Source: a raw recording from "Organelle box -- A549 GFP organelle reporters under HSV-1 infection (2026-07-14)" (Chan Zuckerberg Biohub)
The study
Live A549 human lung adenocarcinoma cells, each well carrying one GFP-tagged organelle marker, are left uninfected or given mCherry-tagged herpes simplex virus 1 (HSV-1) at MOI 3 and imaged on a spinning-disk confocal.

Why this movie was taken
It is one of 32 virus-treated fields (wells C3, D3) with this marker; 18 uninfected fields (A3, B3) are the controls. It was not chosen for what it shows. Four panels show one field: top left, GFP labelled ATG101 (autophagosome formation sites), a maximum projection that may not span the whole cell depth; top right, label-free phase; bottom left, the virus's mCherry, reporting infected cells; bottom right, Hoechst (DNA). The last three are single planes. The marker name is doubtful: the pattern matches EDC4 (P-bodies) on other plates, so lines may have been swapped. Seven frames, 0 to 18 h after virus addition, every 3 h; 0.351 µm per pixel. Contrast is fixed, gamma 0.7, and bright parts can saturate. Bleaching, drift and focus are uncorrected. Cells can move, divide or detach unseen between frames.

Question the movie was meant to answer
Do the GFP marker, cell shape, nuclear DNA and viral mCherry change over 18 h after virus addition, and if so when and in which cells?

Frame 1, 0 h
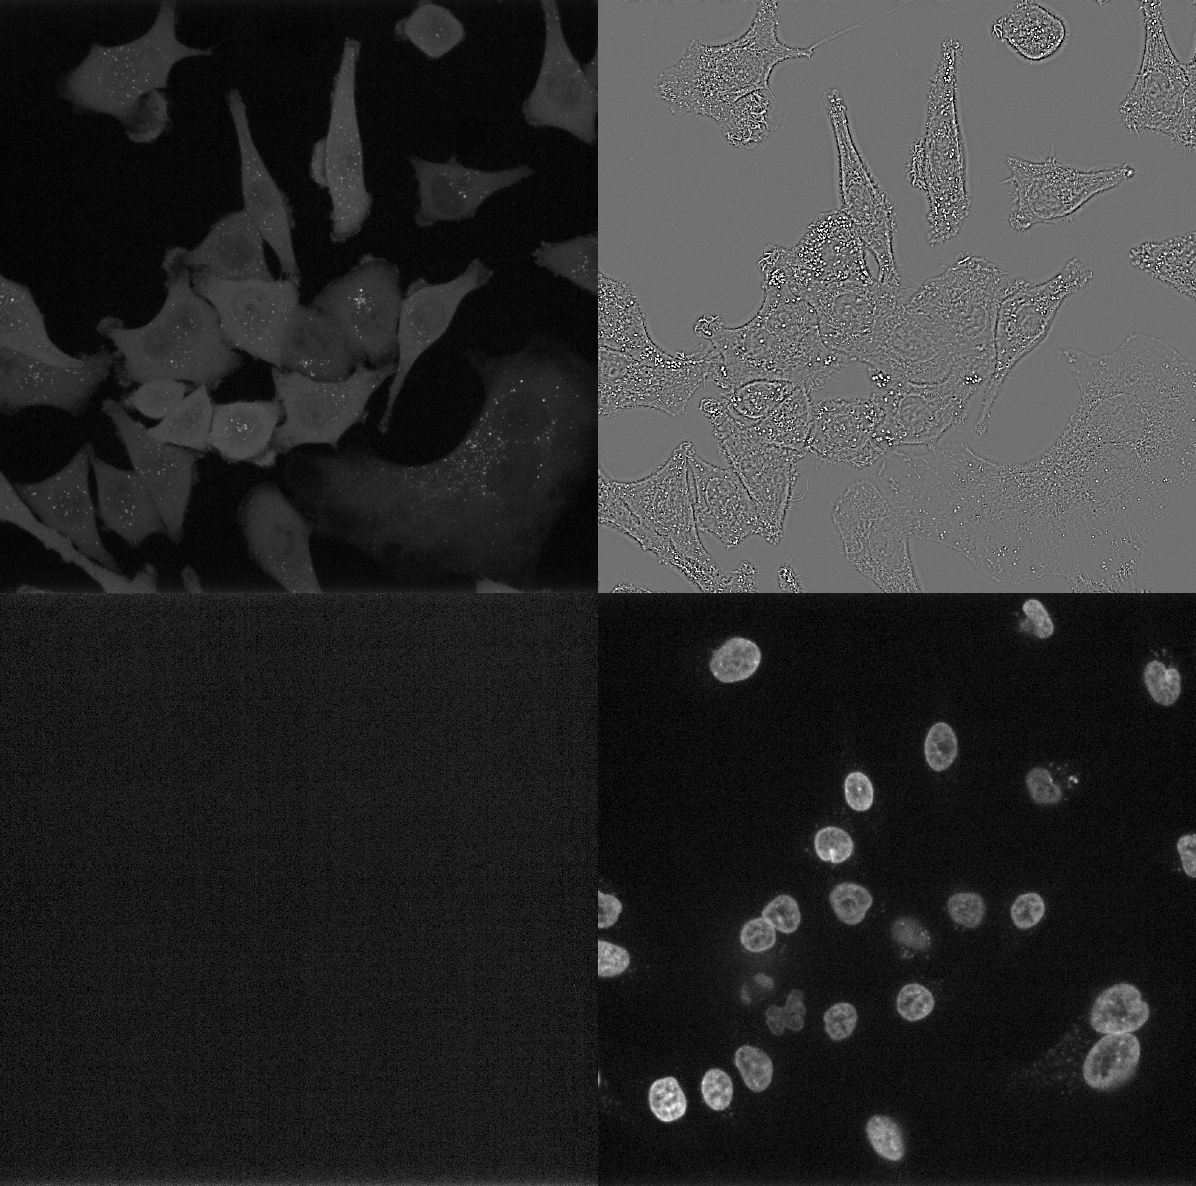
These A549 lung epithelial cells are at the starting line of infection: HSV-1 has just been added, and no cell yet shows viral mCherry above background, as expected before viral genes have made detectable protein. In other work, HSV-1 capsids travel along microtubules to nuclear pores and release DNA into the nucleus, where replication compartments grow and push host chromatin aside. At MOI 3, about 95% of cells should receive an infectious particle if infection is random.

The GFP-tagged protein is partly dispersed through the cytoplasm and partly gathered into small puncta, whose number varies greatly between cells. If it is ATG101, a subunit of the ULK1 complex, the puncta would mark sites where autophagosomes begin; if it is EDC4, they would be P-bodies, where mRNA is decapped and stored. HSV-1 targets both pathways, blocking Beclin 1 with ICP34.5 and cutting mRNA with the vhs nuclease, so puncta alone cannot settle the identity.

Most cells are spread and attached, some in a cohesive cluster, others elongated and apparently migratory. Their nuclei mostly have textured chromatin with dark, probably nucleolar, gaps. One huge, flat cell appears to hold two large nuclei beside abundant puncta, and one clustered cell has a lobed nucleus, so some abnormality predates infection.

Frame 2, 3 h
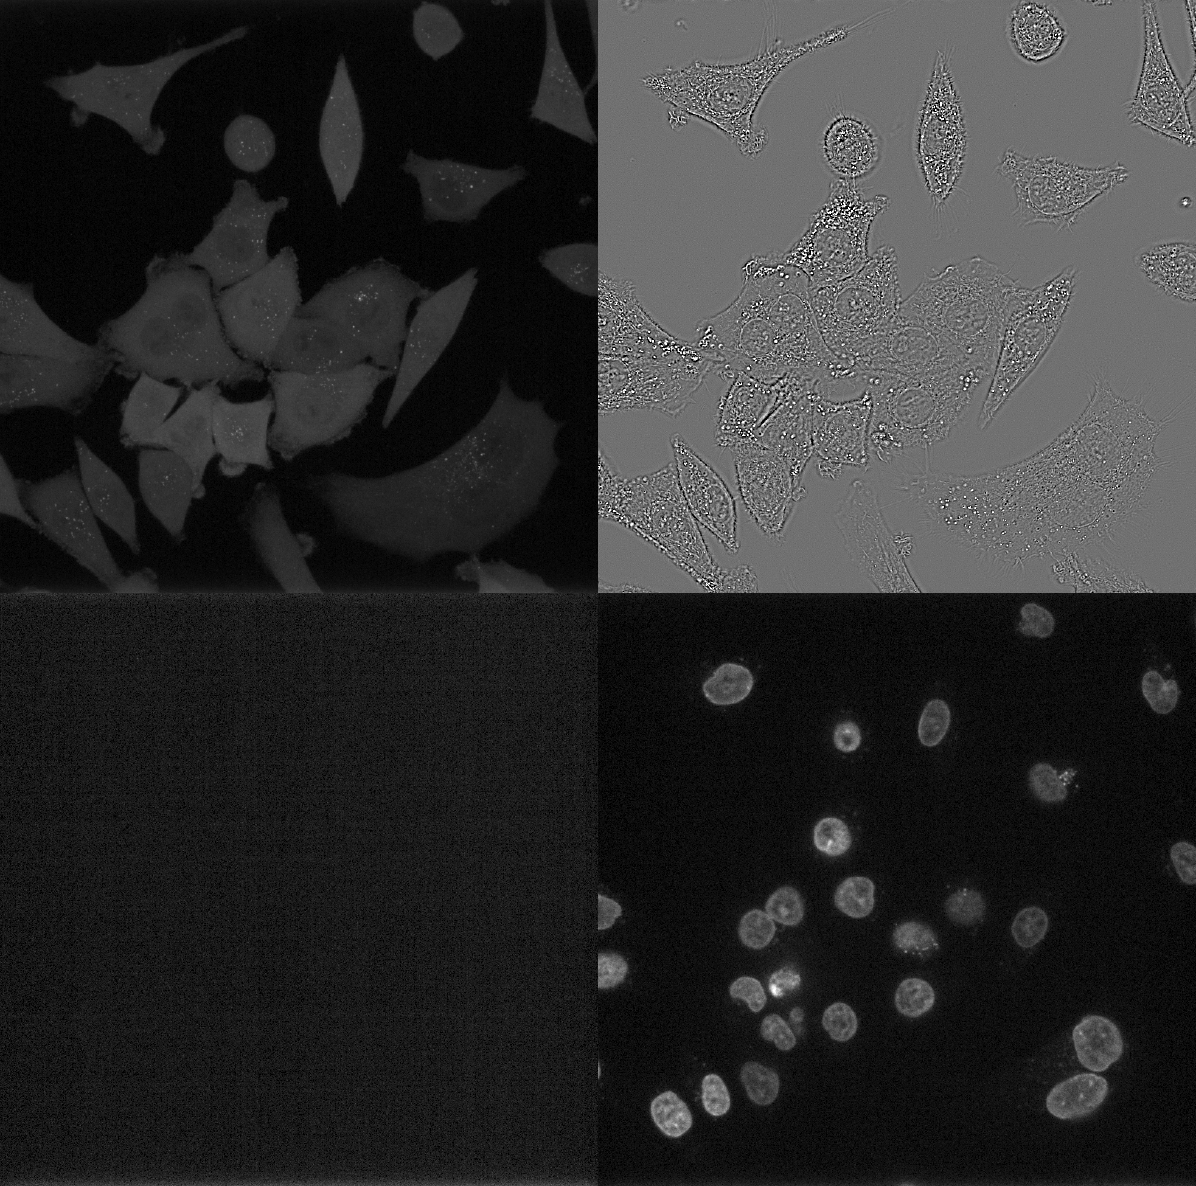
The cells are probably in the early, still unlit phase of infection: viral mCherry remains at background everywhere, so any viral gene expression is below detection and infected cells cannot yet be picked out. In other work, the HSV-1 immediate-early protein ICP4 forms nuclear foci by 2 h and large replication compartments appear from about 4 h (PMC6832731).

The host cells have nonetheless changed shape. The elongated cell above the cluster has drawn in and rounded, and its nucleus is smaller, with DNA in a ring around a dark centre rather than as condensed chromosomes, which argues against metaphase. Early viral rounding or ordinary detachment are both possible. The giant binucleate cell has also pulled in its edge, and cells now cover about 41% of the field instead of 45%, whereas uninfected fields gain cover over the same 3 h.

GFP puncta are fewer in many cells; in the giant one the count falls to about a third. Uninfected fields lose puncta at least as strongly in this interval, so the drop need not be viral. Hoechst also dims in both, so dimmer nuclei are no sign of infection, although a few look smoother with a thin rim. A small, bright DNA body lies over a gap between clustered cells, possibly a dying cell or its fragment.

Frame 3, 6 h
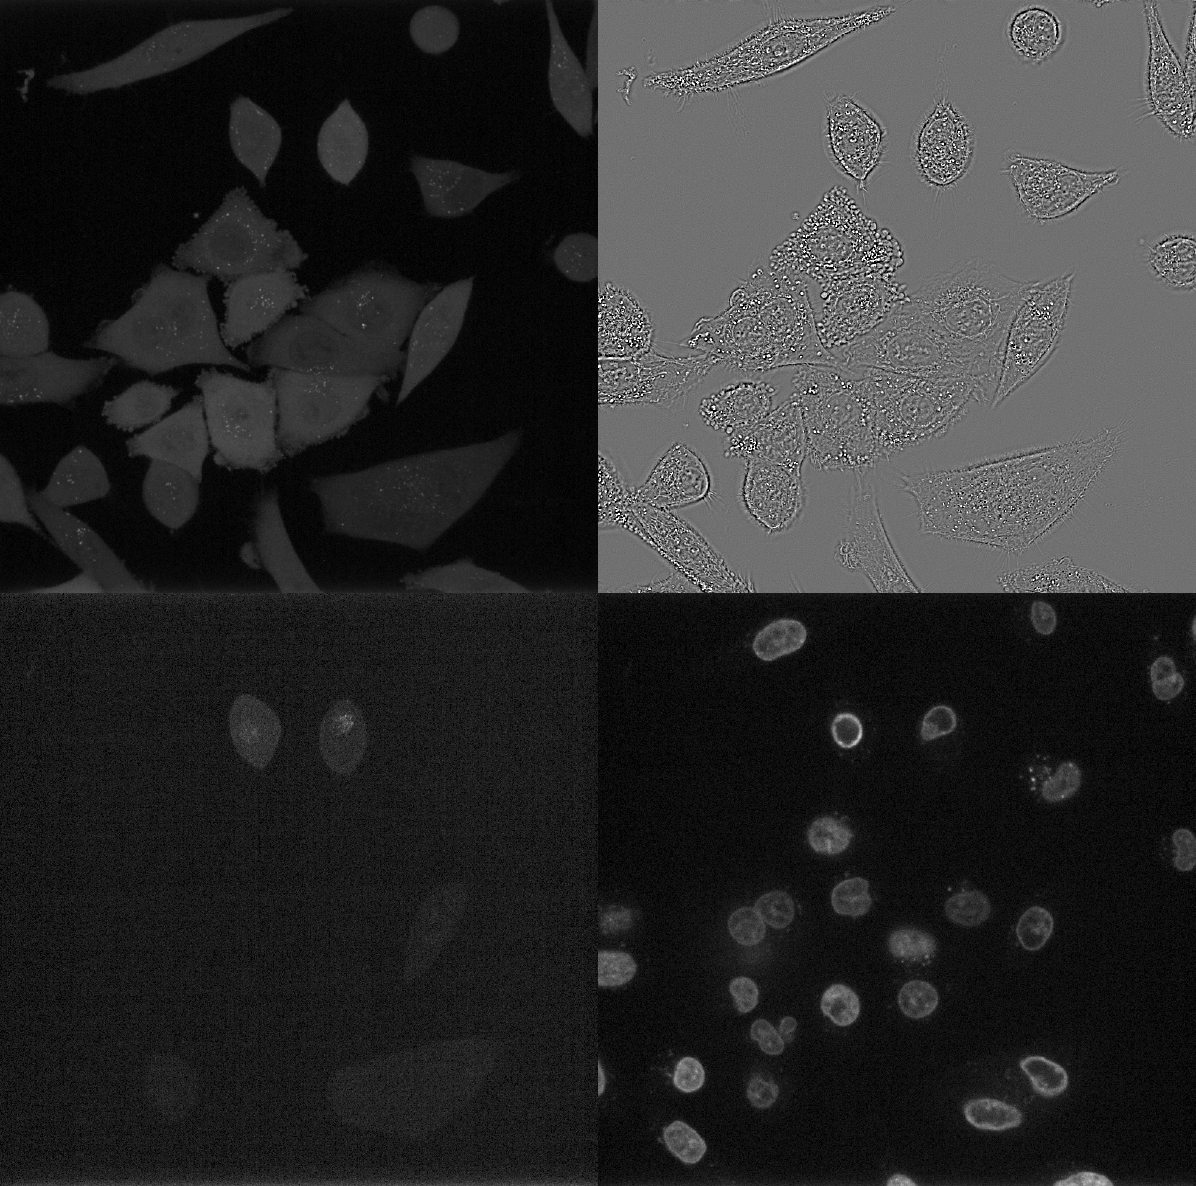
HSV-1 gene expression has now become visible in a minority of cells. Viral mCherry is clear in the two compact cells above the cluster and about a quarter as strong in the giant cell, the spindle cell beside the cluster and a rounded cell at its lower edge. In the two brightest, mCherry concentrates over the nucleus, patchily in one, which would suit a virion protein gathering at assembly sites, though neither the tagged protein nor its kinetic class is stated.

Their nuclei are being remodelled: DNA forms a rim around a dark interior, with leftover chromatin pushed to one end in one cell. The giant cell's two nuclei have hollowed too, so both probably hold expanding replication compartments. The ring nucleus seen at 3 h was therefore probably early infection, not simple detachment.

The giant cell's GFP puncta are now small and faint, down to roughly a sixth of their number at 0 h, and the right-hand compact cell also has few distinct ones. Uninfected fields are at a similar low, so this loss cannot be assigned to the virus. Several cluster cells have knobbly, retracting edges without mCherry; they may be infected below detection.

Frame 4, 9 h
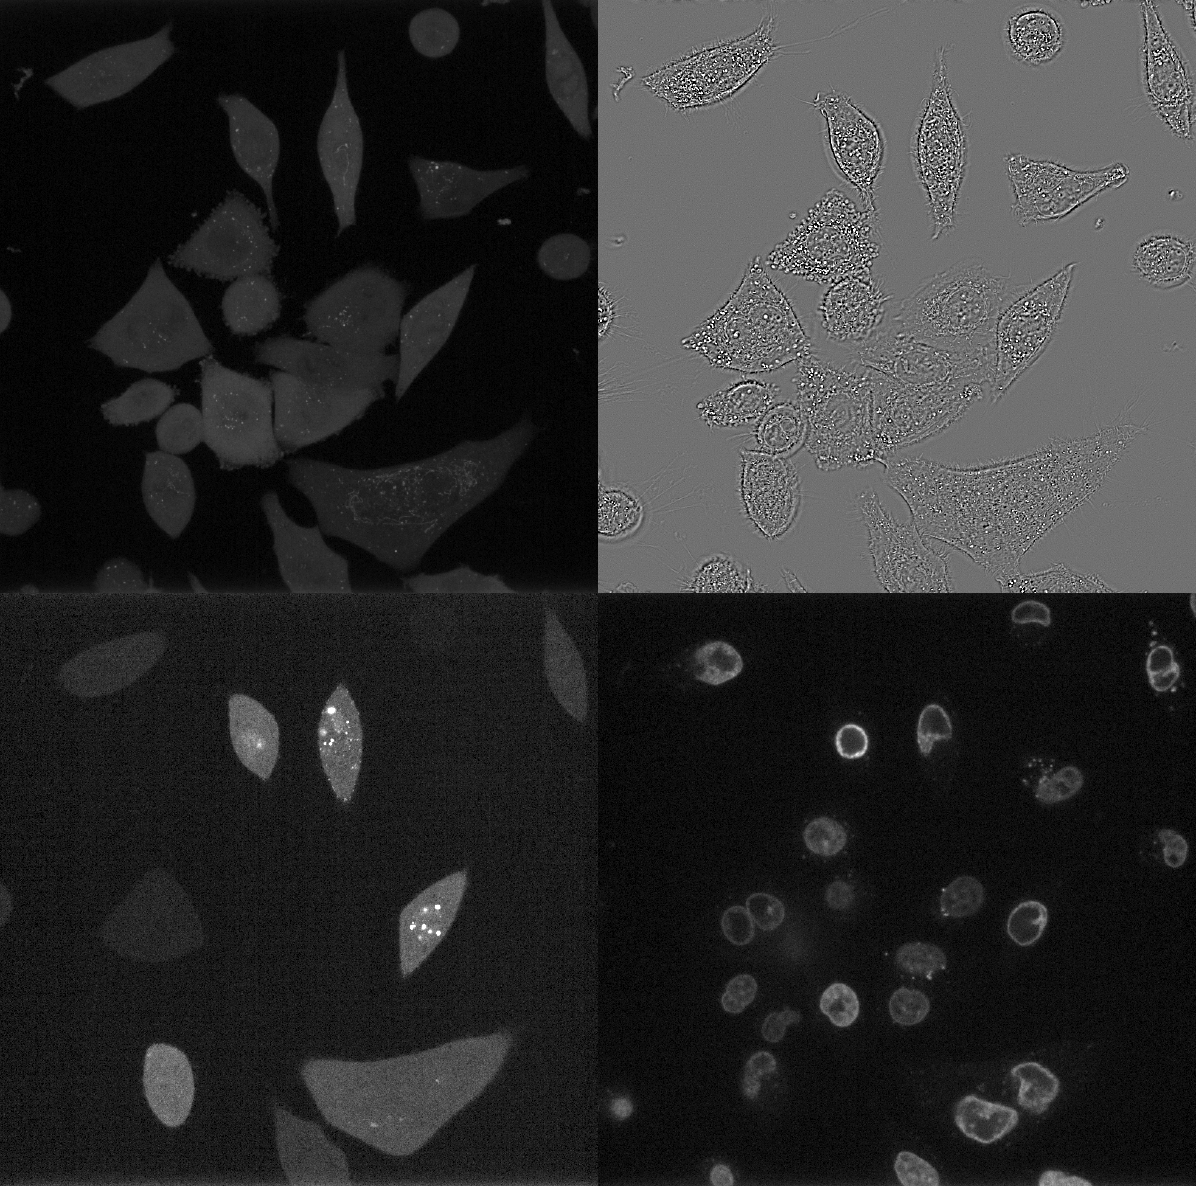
HSV-1 infection is intensifying in the early-lit cells and appearing in new ones. The five cells faint or bright at 6 h now show much more mCherry, about eightfold in the giant cell, and weak signal has appeared in the isolated elongated cell beyond the compact pair, the binucleate cluster cell and others at the margins. Over the spindle cell's nucleus, mCherry now forms several discrete foci, which would suit capsid assembly sites or, as with some capsid tags, protein aggregates (PMC3432071); the right-hand compact cell also has specks toward its edge, possibly particles leaving.

Nuclear hollowing accompanies this spread: both nuclei of the binucleate cluster cell now have thin DNA rims, suggesting replication compartments in each.

In the giant cell, GFP puncta have returned about fivefold, many strung into curved streaks around the nuclei, and the right-hand compact cell has a streak too. Puncta also rebound in two of three uninfected fields, but a comparable binucleate uninfected cell has round spots rather than streaks. Moving puncta could smear in projection.

Spread cells at the far side of the cluster have withdrawn, leaving retraction fibres. Two cluster cells rounded without mCherry, while the compact infected cells re-extended, so rounding does not track expression.

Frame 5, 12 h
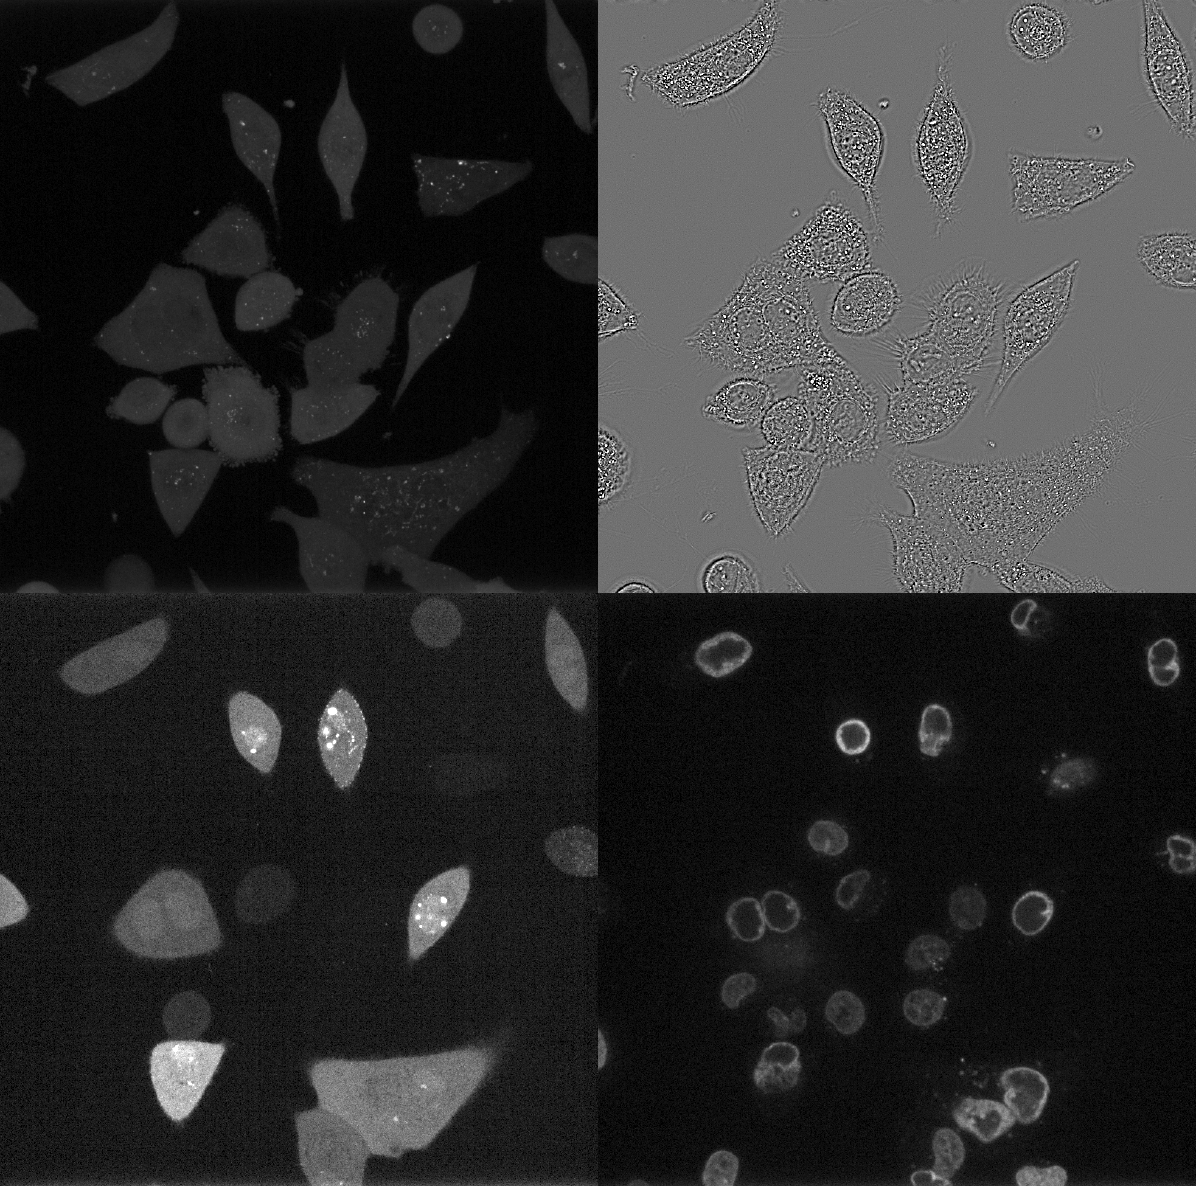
HSV-1 expression is spreading asynchronously: early-lit cells advance while others only now cross detection. New weak mCherry appears in the cluster's upper rounded cell, a small round neighbour lower down and isolated cells, with a trace in the triangular cell. Delayed primary infection is likely, since onset varied by over 3 h between cells even at MOI 5 in other work; but that work also puts first progeny near 6 h (PMC5671993), so early reinfection is not excluded.

The binucleate cluster cell has brightened more than sevenfold, and mCherry is enriched over both hollow nuclei, suggesting shared viral proteins reach both. In the right-hand compact cell, specks now line much of the edge, strengthening the case for outward particle transport, though release is not seen. The isolated elongated cell's nucleus has hollowed, whereas several mCherry-negative cluster nuclei remain filled.

Two still-dark cells on the cluster's right have pulled in together over retraction fibres, and their GFP now shows no clear border, so they are overlapping or beginning to fuse.

The giant cell's GFP streaks have mostly broken into scattered puncta with a few short curved rows left, and the triangular cell's puncta are brighter. The right-hand compact cell's puncta have faded again, so puncta fluctuate rather than track mCherry.

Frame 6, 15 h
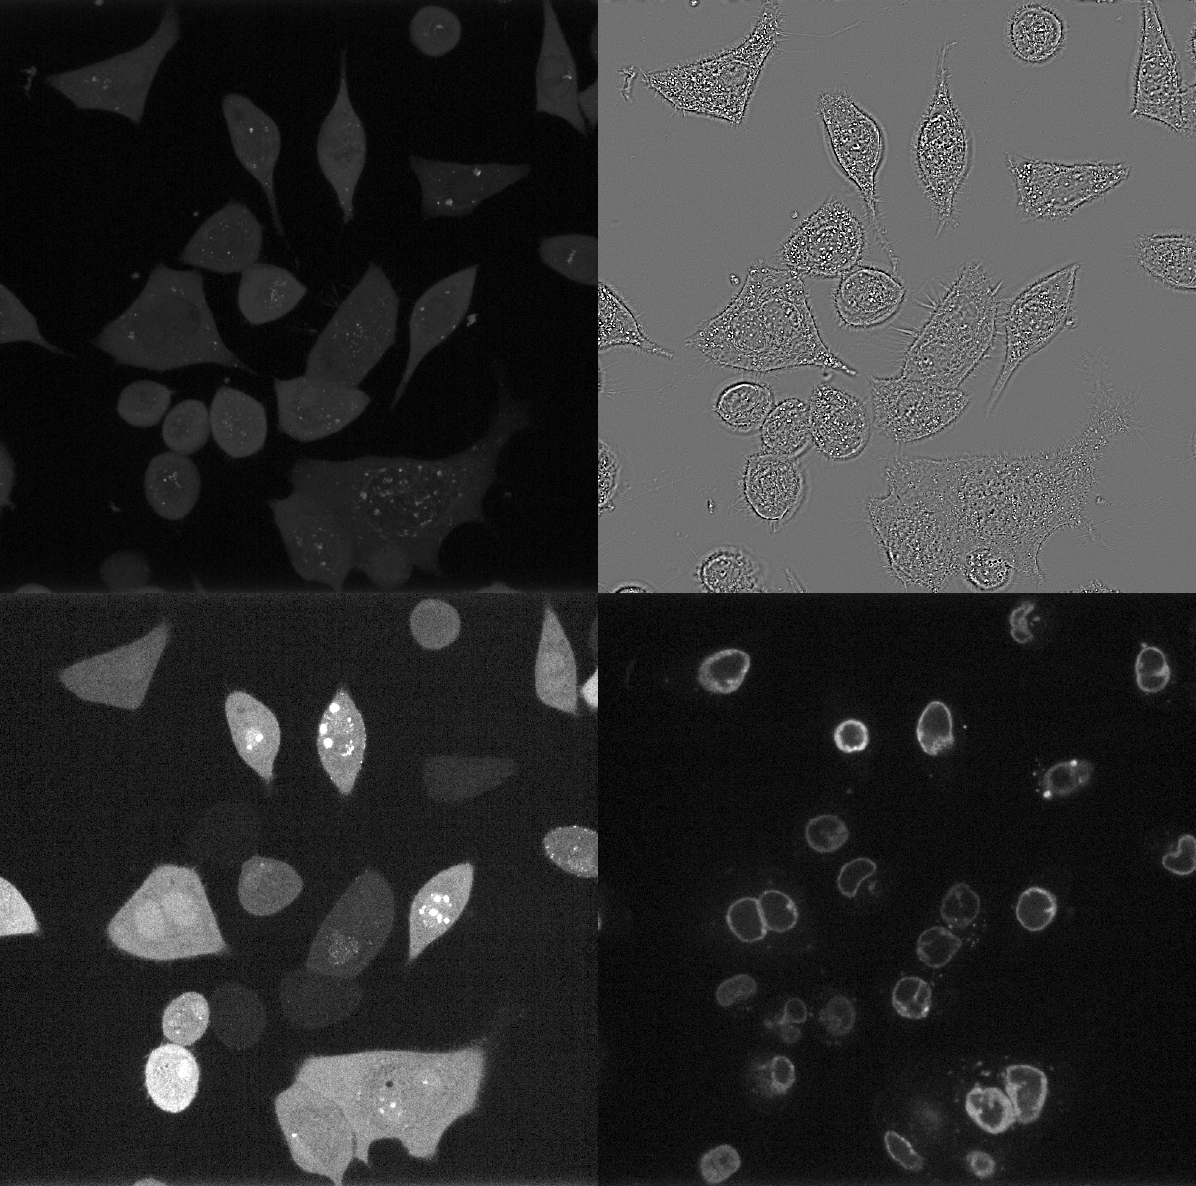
HSV-1 has now reached almost every cell in the cluster, while the first infected cells slow without yet levelling off: the left compact cell has barely changed since 12 h, but the other four early-lit cells rose by roughly a quarter to a half. The right-hand cluster cells, dark at 12 h, now show weak mCherry as their nuclei hollow into thin DNA rims, so nuclear remodelling and expression advance together.

The two of these that had drawn together now form one elongated body with even cytoplasmic mCherry from end to end, sharply brighter than the cell it touches. That favours fusion over overlap, although fusion is rare in ordinary HSV-1 infection (PMC5962101). Fine mCherry specks lie over only one of its two nuclei, perhaps early assembly. The spindle cell's nuclear foci have enlarged and partly merged. Secondary spread is plausible, though late primary infection fits equally. One small cluster cell remains dark, its nucleus still filled.

Adhesion is failing in the lower cluster: knobbly cells have become smooth and round, and the brightest has rounded too. An infected isolated cell has spread wider, however, so rounding is not obligatory.

The giant cell's GFP puncta are coarser and gathered around its nuclei, while the triangular cell keeps only a few, two of them large, as mCherry rises.

